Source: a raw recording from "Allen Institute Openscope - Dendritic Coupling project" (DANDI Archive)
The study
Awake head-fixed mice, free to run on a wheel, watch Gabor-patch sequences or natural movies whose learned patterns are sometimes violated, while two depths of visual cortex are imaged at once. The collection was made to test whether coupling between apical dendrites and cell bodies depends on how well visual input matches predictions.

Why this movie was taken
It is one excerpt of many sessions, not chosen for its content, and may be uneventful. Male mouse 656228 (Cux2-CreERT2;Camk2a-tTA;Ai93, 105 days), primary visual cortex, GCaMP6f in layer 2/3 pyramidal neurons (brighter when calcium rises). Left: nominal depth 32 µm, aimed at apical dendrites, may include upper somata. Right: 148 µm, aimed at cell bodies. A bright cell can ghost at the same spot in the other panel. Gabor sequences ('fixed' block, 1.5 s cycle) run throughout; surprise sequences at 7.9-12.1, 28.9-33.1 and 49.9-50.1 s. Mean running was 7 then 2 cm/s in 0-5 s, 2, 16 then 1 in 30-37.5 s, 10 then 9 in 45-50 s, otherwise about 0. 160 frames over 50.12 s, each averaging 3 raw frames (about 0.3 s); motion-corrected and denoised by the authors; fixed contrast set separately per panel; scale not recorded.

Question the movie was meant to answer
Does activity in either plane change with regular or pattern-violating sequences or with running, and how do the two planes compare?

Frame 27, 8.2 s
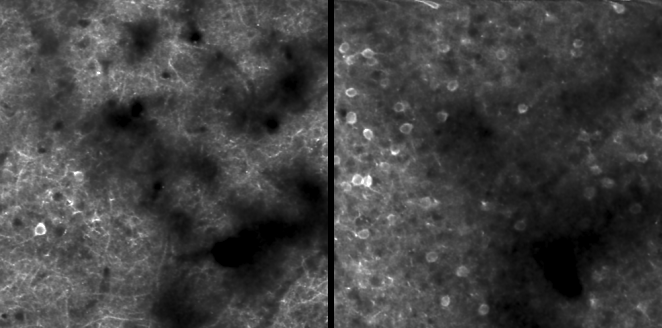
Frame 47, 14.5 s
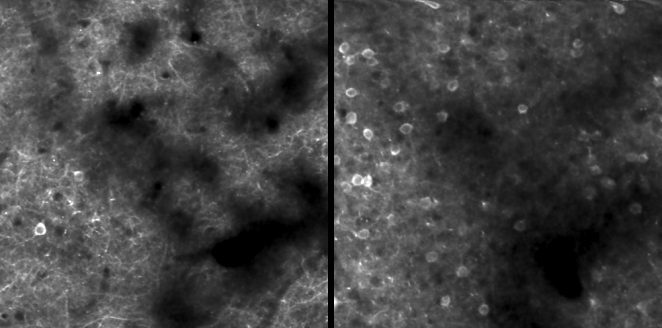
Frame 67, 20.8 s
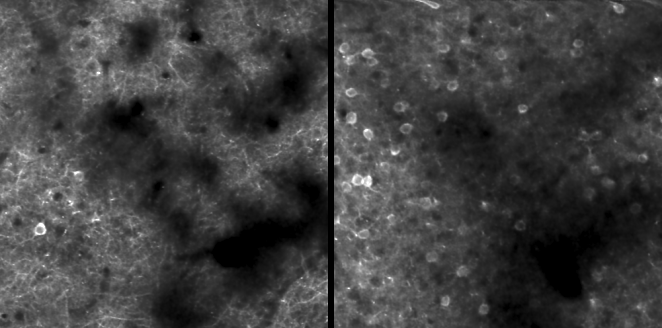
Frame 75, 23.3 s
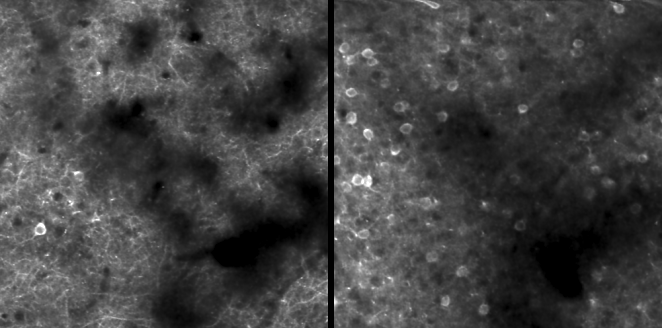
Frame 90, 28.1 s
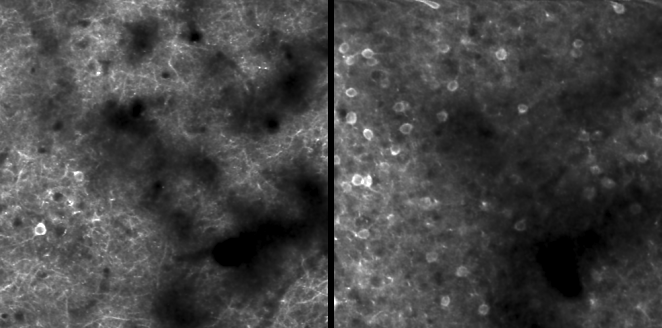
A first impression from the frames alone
A lone shallow process flares at almost the same point of the Gabor cycle each time, on only a few cycles. Seen: the four flares are brief and local, and the mouse is still. Calculated from the noted times: modulo 1.5 s they fall at about 0.7 to 0.8 s, within one frame of each other. The gaps are close to 3, 5 and 4 whole cycles. The violation starts (7.9, 28.9, 49.9 s) put sequence onset near 0.4 s on this scale, so the flares come about 0.3 to 0.4 s into a sequence, in both violating and regular sequences. The notes treated this process as intermittent and did not link it to the stimulus. Inference: a thin dendrite or bouton cluster could receive input tuned to one sequence element that succeeds only occasionally. It was found after looking at several elements, so four events could still align by chance.

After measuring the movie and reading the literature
Dendrite flares follow Gabor sequence onset, an ordinary response
A thin nerve-cell process near the surface of visual cortex flares on 8 of 33 repeats of a picture sequence, each time just after the first picture appears, which is an ordinary visual response; why it skips the other repeats was not determined.

The decisive test of why this process skips cycles could not be run: the orientation shown on each cycle is not supplied. An indirect test found nothing, and its positive control failed too. What follows is firm on timing and open on cause.

The first reader saw a process at the lower left edge of the shallow plane flare four times at one point of the Gabor cycle. The flares are real: in 4 of 4 frames this spot is the largest change in the plane, with dF/F of 0.27 to 0.43 against 0.02 to 0.04 in the background and at most 0.1 pixel of image shift.

The process is not lone and the count was low. Segments B and C and a deep-plane spot correlate with it (0.71 to 0.88). A and B flare together on 8 of 33 cycles, not four. The extra flares strengthen the timing claim: 8 of 8 half-rises lie between -0.04 and +0.20 s from the inferred sequence onset (p about 1e-5 against random or jittered times). The four events that the first reader did not use agree by themselves (p 0.018, and 0.004 against the predicted phase). Nothing ties the flares to violations (7/27 regular, 3/6 surprise, p 0.34), though six cycles give little power.

Could processing make this? Three-frame averaging limits timing to about 0.1 to 0.3 s, denoising may smear events, and this is 50 s picked from a session of about 65 minutes. None of these favours 1.5 s: ten control periods give 0 to 2 locked elements per panel, and the natural-movie clip from the same mouse gives 0 of 26 clusters. Locked clusters are common with Gabors: 8 of 32 here, and 9/25, 13/28, 4/109 and 16/74 in the other four Gabor movies. So this is an ordinary response to sequence onset.

Against a simple story: C misses 2 and the deep spot 3 of the 8 joint cycles; B fires alone at 25.9 s and the deep spot alone at 10.9 s; two events fall in running bins; and at rest the whole shallow plane rises more on hit cycles (p 0.045, uncorrected), which hints at state or gain. Orientation tuning would predict about 8 of 33 cycles if this block, like the predecessor experiment, draws one of four orientations per sequence. That match in number is suggestive only. Occasional synaptic failure, the first reader's idea, stays possible and unshown.

The nearest paper opened, PMC10192216, already reports onset responses of dendritic ROIs to these sequences. Only this single example is left as new. Aligning the full session to the stimulus table, split by orientation, would settle the cause.

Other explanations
For the timing: chance 0.02 (p about 1e-5; held-out p 0.018 and 0.004). Sampling beat, motion, crosstalk or neuropil leak 0.03: control periods near zero, shift at most 0.1 px, no same-spot partner; neuropil is itself weakly cycle-modulated, but by far less than the flares. Surprise 0.02: 7/27 regular v 3/6 surprise, p 0.34; low power, only six surprise cycles.
For the skipped cycles: (a) orientation tuning, about 0.5, untested. (b) Response gated by brain state or general gain, about 0.25: at rest the shallow plane as a whole rises more on hit cycles (1.48 v 0.44, p 0.045 uncorrected; deep p 0.107), but not over all cycles (p 0.26, 0.28). (c) Local input or branch failing, the first reader's idea, about 0.25: segments disagree on some cycles (B alone at 25.9 s; deep spot alone at 10.9 s; C and deep spot miss 2 and 3 of 8), but A and B rise together on 8 cycles. Running: 2 of 8 events, at 33.7 and 48.9 s, fall in running bins.

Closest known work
PMC10192216 (opened), nearest: same Gabor design, onset responses in dendritic ROIs. Differs: other mice, one plane at a time. Left as new: only this single example and its co-active segments.
PMC10860604 (opened): same predecessor data, pattern-violation responses and orientation decoding; passages read do not single out sparse onset-locked processes.
PMC10849505 (opened): L2/3 V1 sequence learning; after training, sparser responses and more cells active at or near stimulus onset; different stimuli.
PMC6974354 (abstract only): V1 layer 5 tufts, mostly tuft-wide transients.
PMC8979587 (abstract only): branch-specific failure of spike-evoked calcium in L2/3 dendrites.
PMC7132908 (abstract only): sparse, unreliable V1 responses near threshold.

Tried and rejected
Same-spot crosstalk. Edge motion. Overlap with the large dendrite lit at 31.8 s: segment A frames 100-106 excluded. Deep (300, 3) as partner, r 0.24. Surprise effect, p 0.34. Ten control periods. Jitter null and rest-only events. Merging correlated points, which cut the FDR counts. Shared population pattern on hit cycles: null result, positive control failed, so uninformative.
Limits: z > 4 and z > 5 thresholds; display values are gamma-compressed; the whole-plane neuropil in this movie is not outstanding at 1.5 s (rank 0.69 shallow, 0.93 deep among periods); one non-Gabor control only.

